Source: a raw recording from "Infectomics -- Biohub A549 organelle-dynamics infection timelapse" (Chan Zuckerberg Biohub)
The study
Live A549 human lung adenocarcinoma cells carrying fluorescent reporters are imaged in 3D over time on Mantis, a combined label-free and light-sheet fluorescence microscope, under three conditions: uninfected, dengue virus (MOI 5) and Zika virus (MOI 5). With this marker, 81 fields were filmed per condition, one well each.

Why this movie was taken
It is one field of the uninfected control, well B2, with no virus or vehicle added, for comparison with the infected wells. Left panel: fluorescence, green = CAAX-mScarlet (plasma membrane), magenta = H2B-IFP (nucleus). Right panel: label-free phase of the same field, one plane. 11 frames, 120 min apart, from 5 h to 25 h after the other wells were infected (taking the archive's 'hours post perturbation' as the first frame). 0.260 µm per pixel. Fluorescence is a projection that may not span the cells' whole depth, reduced in size, gamma 0.7, fixed contrast; the brightest parts can saturate. No correction for bleaching, drift or focus was added. Fields of one well can overlap, so they are not independent replicates. The field was not chosen for what it shows and may be uneventful.

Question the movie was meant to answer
How do the membrane, nuclei and label-free appearance of uninfected cells behave over these 20 h, as a baseline for the infected wells?

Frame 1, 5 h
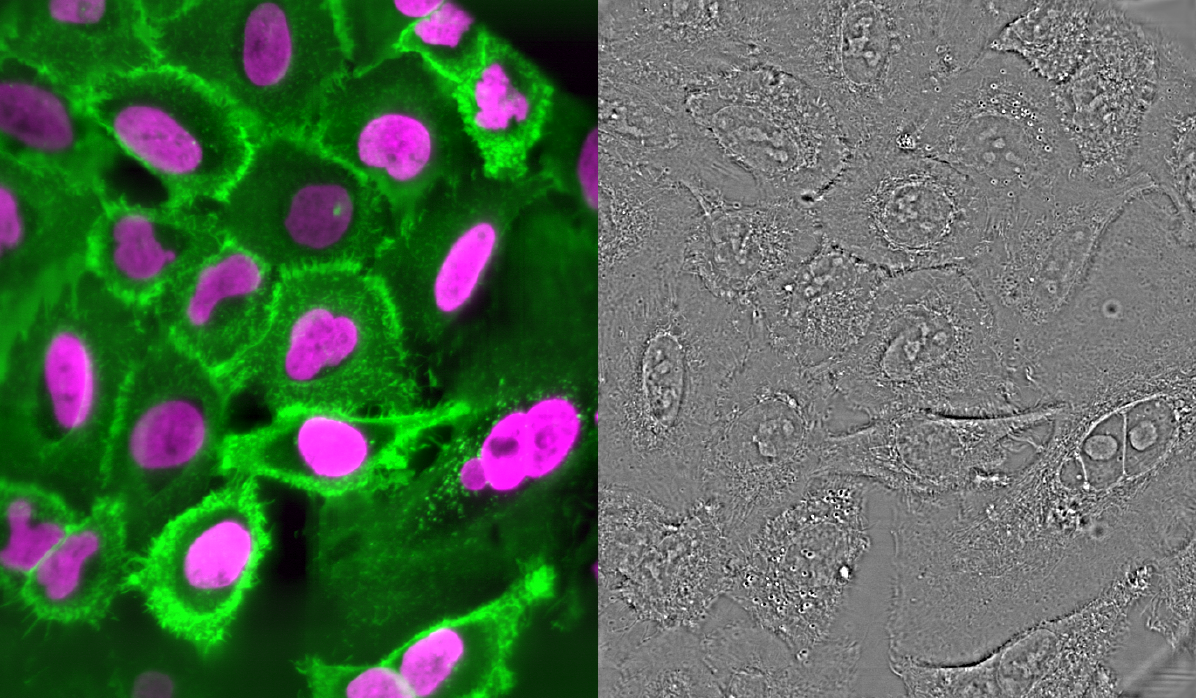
These are A549 cells, a human lung adenocarcinoma line with alveolar epithelial features, which attach, spread, crawl and divide as a loose sheet. The lipid-anchored CAAX-mScarlet reports the plasma membrane and some internal membranes, while H2B-IFP sits in nucleosomes and reports chromatin. Phase adds unlabelled structure: nucleoli, granules, droplets and vacuoles. Dengue and Zika replicate on rearranged ER membranes and can round or kill cells, so this uninfected well shows how much change arises without virus.

At 5 h the sheet is nearly closed, with small gaps, and most cells are flat, adherent and in interphase. CAAX marks fringes of fine protrusions, probably microvilli, filopodia or retraction fibres, where neighbours meet. Nuclei are mostly smooth ovals, with H2B-poor holes that probably match the nucleoli seen in phase; I see no clear mitotic figure. Reporter brightness varies between cells, more likely through expression than health.

The population is already heterogeneous. Several nuclei are lobed or indented, and one very broad cell appears to carry at least two large, pressed-together nuclei plus a small chromatin body, with CAAX puncta, probably endosomes or Golgi-derived vesicles, beside them. Failed cytokinesis or missegregation could explain this, as is common in aneuploid tumour lines. Such abnormalities cannot by themselves signify infection.

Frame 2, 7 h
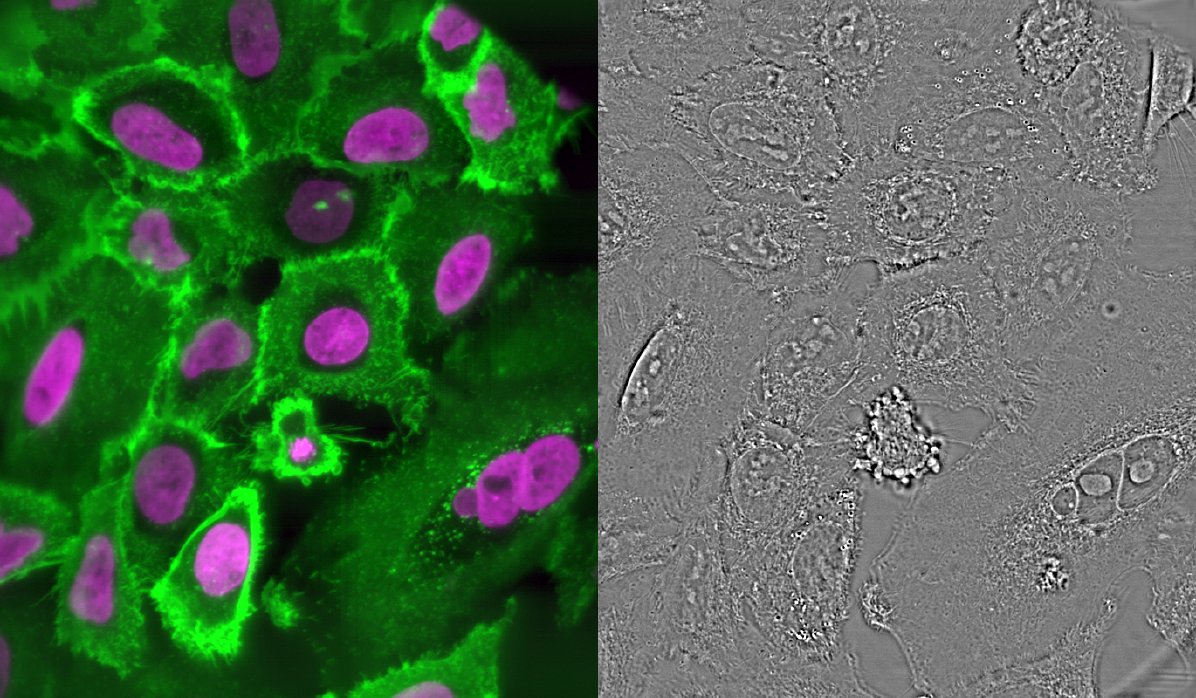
One spread cell has rounded up and is most likely in mitosis, possibly a faulty one. The elongated cell beside the broad multinucleate one has become a contracted, blebbing, two-lobed body, coarse and granular in phase. Its H2B is a bright, ragged clump about 7 µm across, as expected if condensed chromosomes are only partly captured in the imaged depth. Only one lobe holds visible chromatin; the other is an empty, CAAX-lined compartment. Thin CAAX strands, probably retraction fibres, still cross the ground it left, and actomyosin-driven blebbing is common at mitotic exit. Early apoptosis can look similar and is not excluded, though added virus cannot be the cause. Respreading with a large nucleus would favour mitosis; persistent debris would favour death.

The neighbour above has smoothed its lobed nucleus into an oval, and other indented nuclei have rounded up too. Some lobing is therefore reversible, perhaps from early G1 nuclear re-expansion or changing cytoskeletal tension, rather than missegregation. The multinucleate cell keeps its pressed-together nuclei, small chromatin body and CAAX puncta, so that state is stable. H2B falls in nearly every nucleus at once, by about 40% or more in the multinucleate cell, so bleaching is likelier than a change in the cells.

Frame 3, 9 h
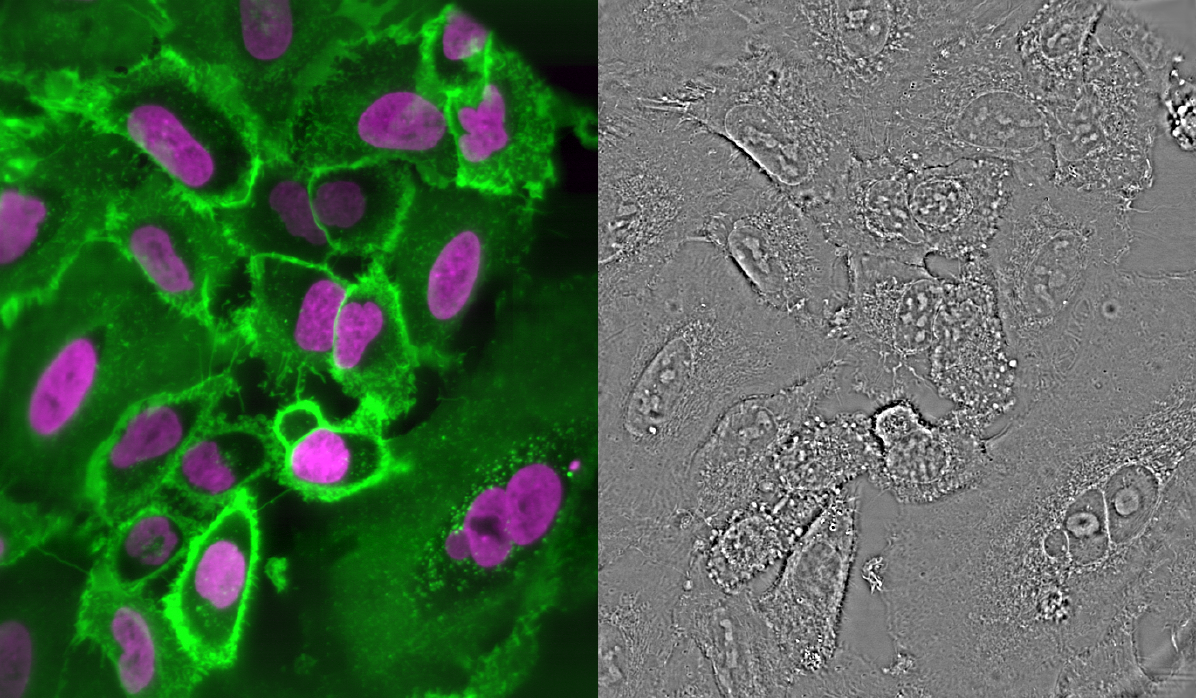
The sheet is proliferating, with probably three divisions completed in these two hours. Where one dim-H2B nucleus sat in the upper centre, two equally dim nuclei now lie either side of a fresh CAAX-lined boundary; each has roughly half the parent's H2B, as equal segregation would give. The cell below likewise gives way to a tightly apposed pair within its former territory. In the lower-left group an extra nucleus appears, and two cells there have small, crumpled nuclei and a granular, blebbing surface in phase, consistent with recent mitotic exit. Cytokinesis would lay down such partitions, and A549 mitosis can fit between frames. The chromosomes themselves were not caught, so sister identity is inferred, least securely in the lower left, where cells also move.

The cell that was rounded and blebbing at 7 h has probably respread: its site holds an adherent cell with one large, very bright H2B nucleus. Beside that nucleus sits the same membrane-lined, H2B-free compartment. Most of the chromatin therefore seems to have stayed in one body, as an unequal or failed division would leave it.

The multinucleate cell keeps its nuclei and CAAX puncta, without dividing or resolving.

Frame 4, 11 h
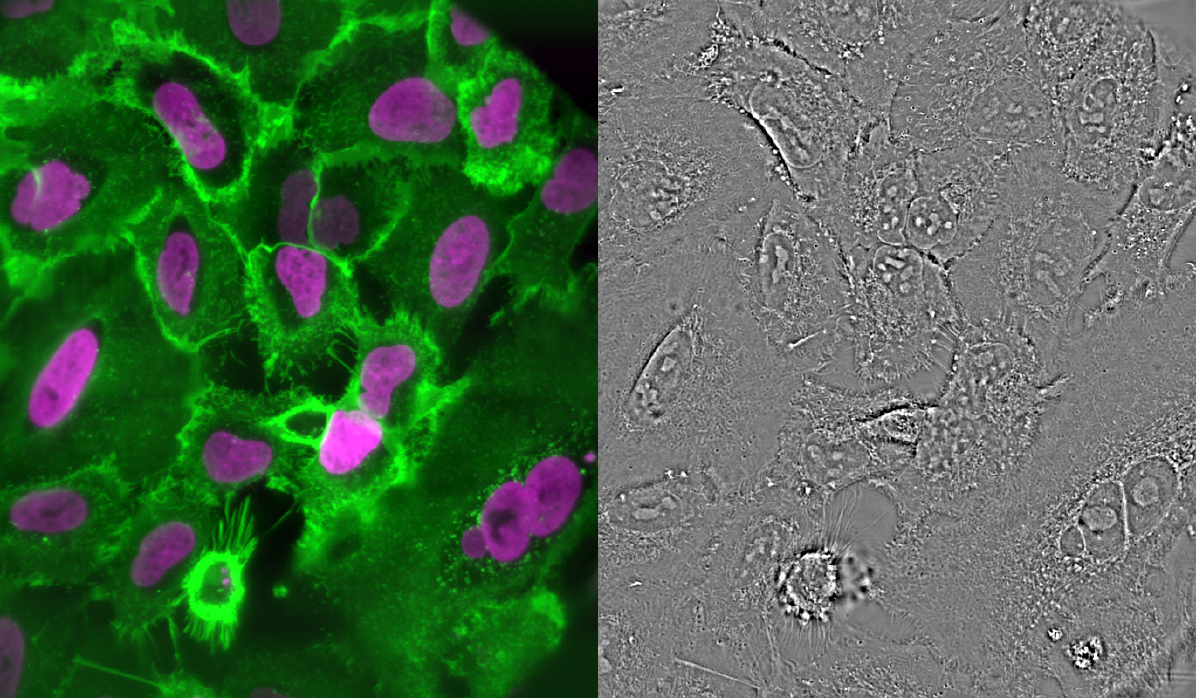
The elongated cell at the lower left has pulled in and rounded up, leaving taut, radiating CAAX retraction fibres still anchored to the ground it occupied. Its large interphase nucleus at 9 h is reduced to faint H2B specks. Mitotic rounding is plausible, since cortical actomyosin would lift the cell and could carry condensed chromosomes above the imaged depth. Early death would also fit, as phase shows a coarse, ragged body with blurred material beside it. Two daughters or persistent debris would decide.

The bright-H2B cell stays adherent and flattens further, still with one large nucleus. Its membrane-lined compartment has narrowed but holds no H2B, so it has formed no second nucleus.

The apposed central pair has separated across a gap spanned by fine CAAX strands, probably by crawling apart, which shows two independent cells but not that they were sisters. The upper dim-H2B pair remains together, while the lower-left group disperses and cannot be tracked securely. The multinucleate cell keeps its nuclei.

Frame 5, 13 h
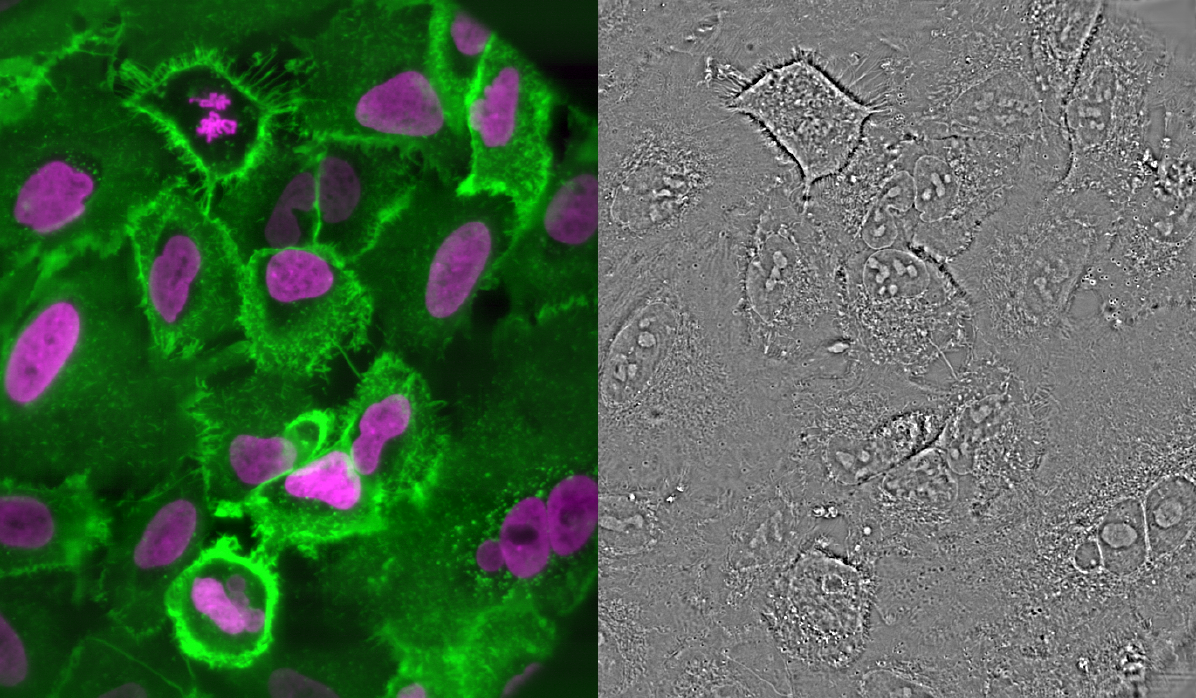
The first clearly resolved chromosome segregation in this uninfected well is under way. The upper-left cell had an oval nucleus at 11 h, but its chromatin is now two roughly parallel sets of condensed chromosomes, about 6 µm apart, and phase no longer shows a nuclear outline. This is probably early anaphase, with chromosome arms still projecting from each set; an unaligned prometaphase ring cut by the limited imaging depth is less likely. The cell stays fairly flat, but its edges have pulled in, leaving CAAX-lined retraction fibres that probably keep it anchored.

The cell rounded at 11 h has respread and again holds abundant chromatin, which argues against my early-death alternative. It shows one elongated, lobed nucleus with dimmer small lobes rather than two separated daughters. Mitotic slippage or failed cytokinesis could give this shape, as could early G1 nuclear reassembly with the sister unseen; rounding without mitosis is also possible.

The bright-H2B cell persists with a reshaped nucleus. The membrane-lined compartment now sits against its left neighbour, so I can no longer assign it to either cell. Spreading cells have narrowed the central gap, and the multinucleate cell is unresolved.

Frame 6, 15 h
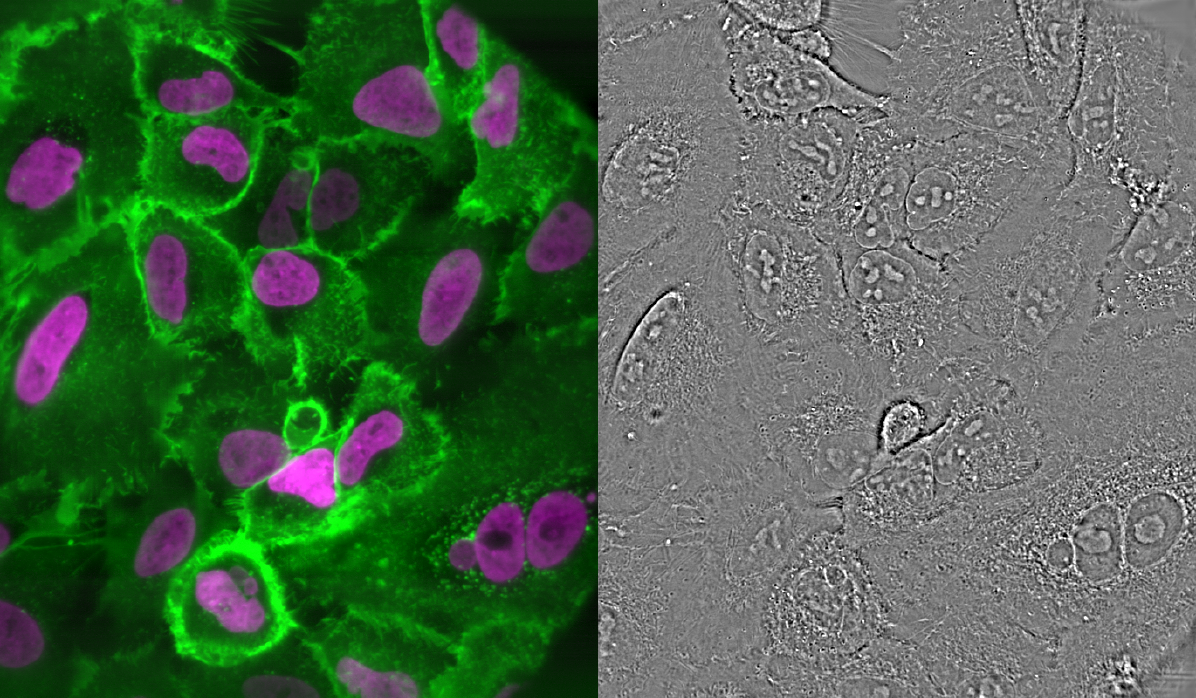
The upper-left cell has completed mitosis and cytokinesis, the first division here that can be followed from condensed chromosomes to two daughters. Where its ragged H2B clumps lay, two similarly sized, indented nuclei now sit on either side of a CAAX-lined boundary. Their smooth outlines and elongated nucleoli in phase show that nuclei have reassembled and rRNA synthesis has probably resumed. The cells are already spreading, consistent with early G1. These curved daughter nuclei support early G1 as one source of the reversible lobing noted earlier.

The lower-left cell keeps its single lobed nucleus and small chromatin lobes, and no sister has appeared. That favours mitotic slippage or failed cytokinesis over an unseen sister, although its mitosis was never caught. Its thick CAAX rim suggests it remains partly rounded.

The membrane-lined compartment is now a closed, H2B-free, refractile sphere at the cell junction, more like a bleb or anucleate fragment than a vacuole. The multinucleate cell's nuclei shift together, still undivided, with CAAX puncta alongside.

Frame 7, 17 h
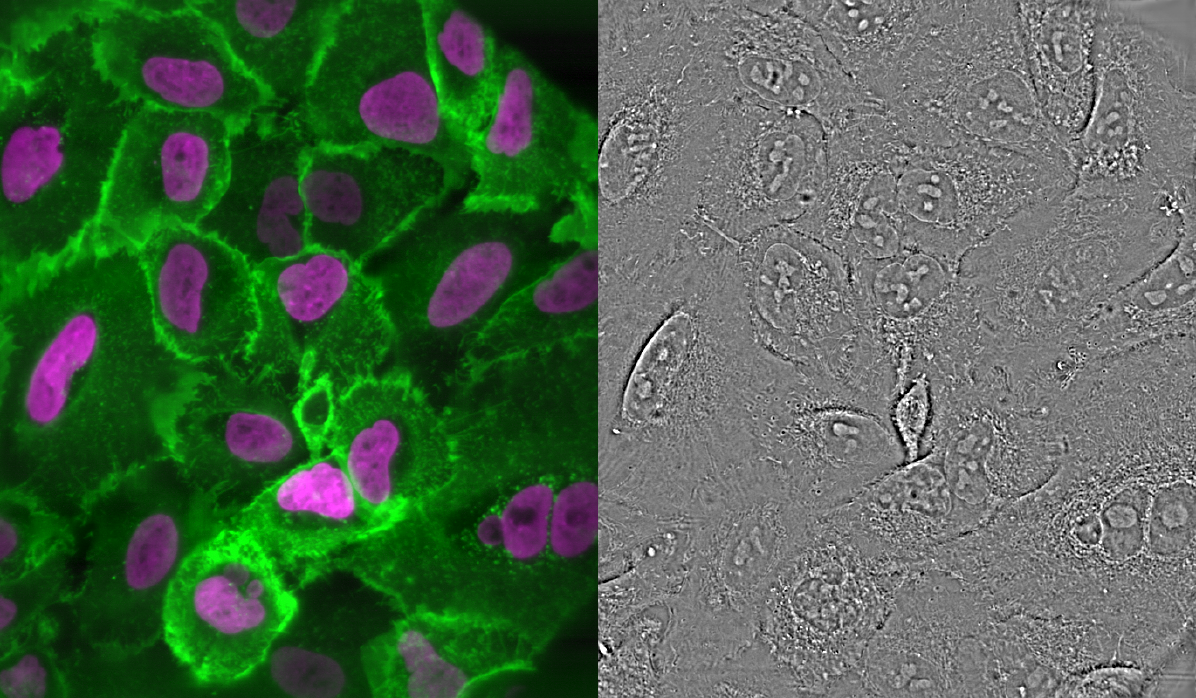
The newly divided upper-left pair is settling into interphase. Both daughters have spread, and their curved nuclei have relaxed into smoother, more elongated ovals with clear nucleoli in phase, as expected when the nuclear envelope expands and the cytoskeleton flattens the cell in G1. Meanwhile, the central cell and the long-nucleus cell at the left gain nuclear notches without dividing, so mitotic exit cannot explain all the indentation. Changing cytoskeletal tension probably contributes.

The H2B-free sphere is now drawn into a spindle, tethered by CAAX-rich processes toward the central cell above and the bright-H2B cell below. This argues against a free bleb and fits an attached anucleate fragment or trapped cell process, stretched as its neighbours crawl.

The lower-left cell still has one lobed nucleus with small chromatin lobes and no sister, so its abnormal state is stable. The multinucleate cell stays undivided, with fewer CAAX puncta visible, though phase granules persist. I see no clear new mitosis or death.

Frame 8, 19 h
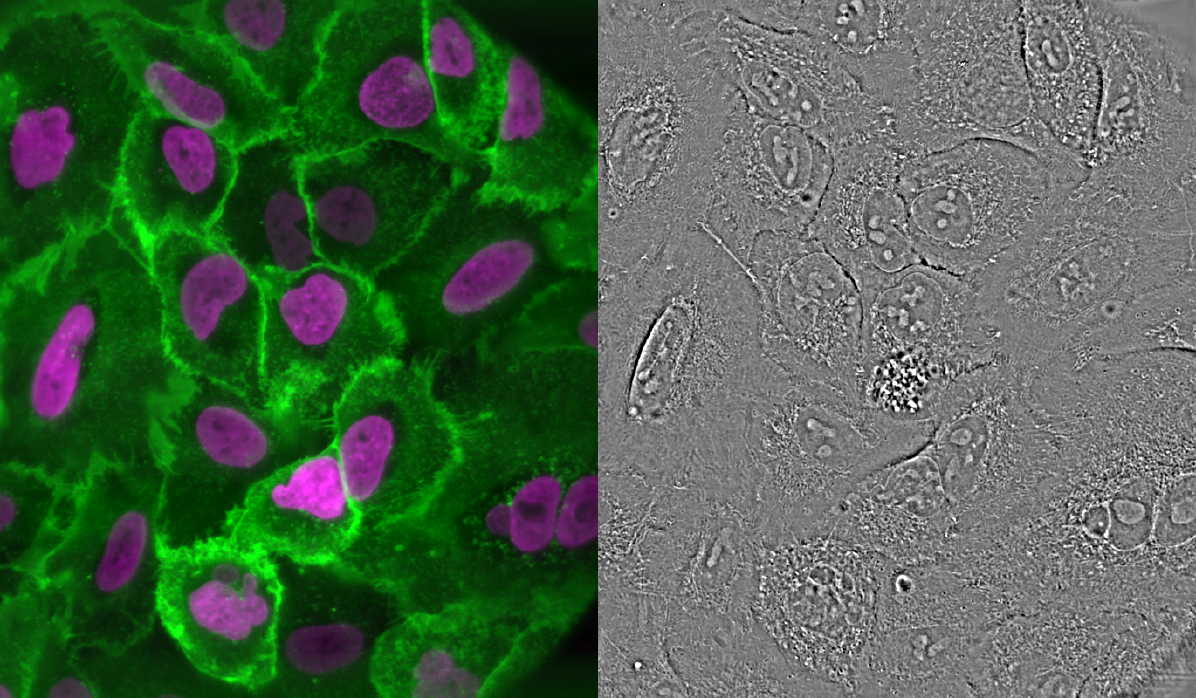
A cell at the upper right is entering mitosis. Its large nucleus has rounded slightly, its H2B has turned from smooth to coarsely granular, and the nucleoli seen in phase at 17 h have disappeared. Chromosome condensation with nucleolar disassembly is characteristic of prophase, and the cell is still flat.

Meanwhile the spindle-shaped compartment between the central and bright-H2B cells has broken down. In its place, phase shows a compact cluster of refractile granules, with a diffuse CAAX meshwork and no H2B, and its tether to the bright-H2B cell is gone. The compartment has lacked H2B since it appeared as one lobe of the blebbing cell at 7 h, so the best reading is an anucleate fragment of that faulty division disintegrating. Engulfment of its debris has probably begun or will follow, but nothing here reports it; a small cell lacking H2B-IFP cannot be fully excluded.

The surrounding cells stay adherent. The central cell and its left neighbour now share a straight CAAX-lined border, consistent with tighter contact. Nuclear shape remains labile: the left neighbour's nucleus indents further and the bright-H2B nucleus gains a bud, while the notched nucleus beside it smooths into an oval, favouring changing mechanical load. The lower-left cell's lobed nucleus and the multinucleate state persist.

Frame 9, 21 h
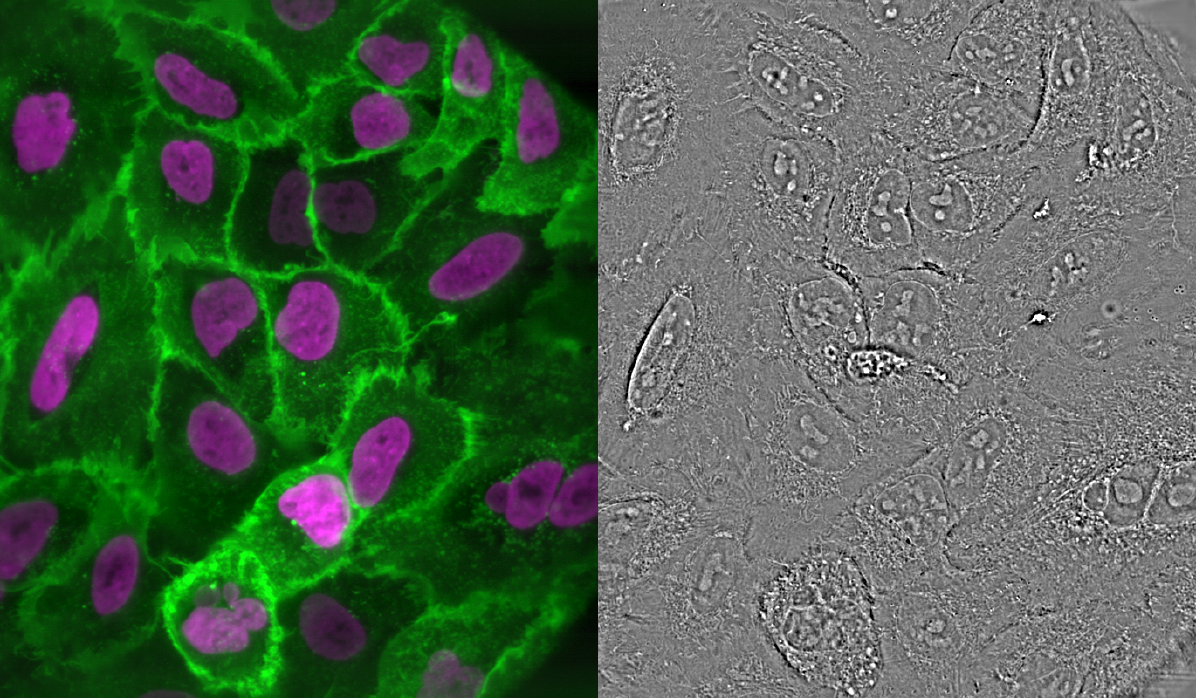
The upper-right cell has completed the mitosis it was entering at 19 h. Its single condensing nucleus is replaced by two smaller nuclei with similar H2B signal, separated by a new CAAX-lined border. Prophase to cytokinesis therefore took no more than about two hours, and both nuclei already show nucleoli in phase, consistent with early G1.

The remains of the collapsed compartment are being compacted or cleared. The diffuse CAAX meshwork has gone, neighbouring membranes extend across the site, and phase shows a smaller, drawn-out refractile body. Bright CAAX puncta now lie inside the central cell close to it, so engulfment into phagosomes is possible, but ordinary endosomes or debris sitting above the sheet would also fit. No chromatin appears, as expected of an anucleate fragment, so the loss of a whole cell is unproven.

The bright-H2B nucleus has largely reabsorbed its bud while the long left nucleus gains a waist, again suggesting changing load. The lower-left cell pulls in further, its lobed nucleus intact, and the multinucleate cell remains undivided. A neighbour spreads in from the left edge.

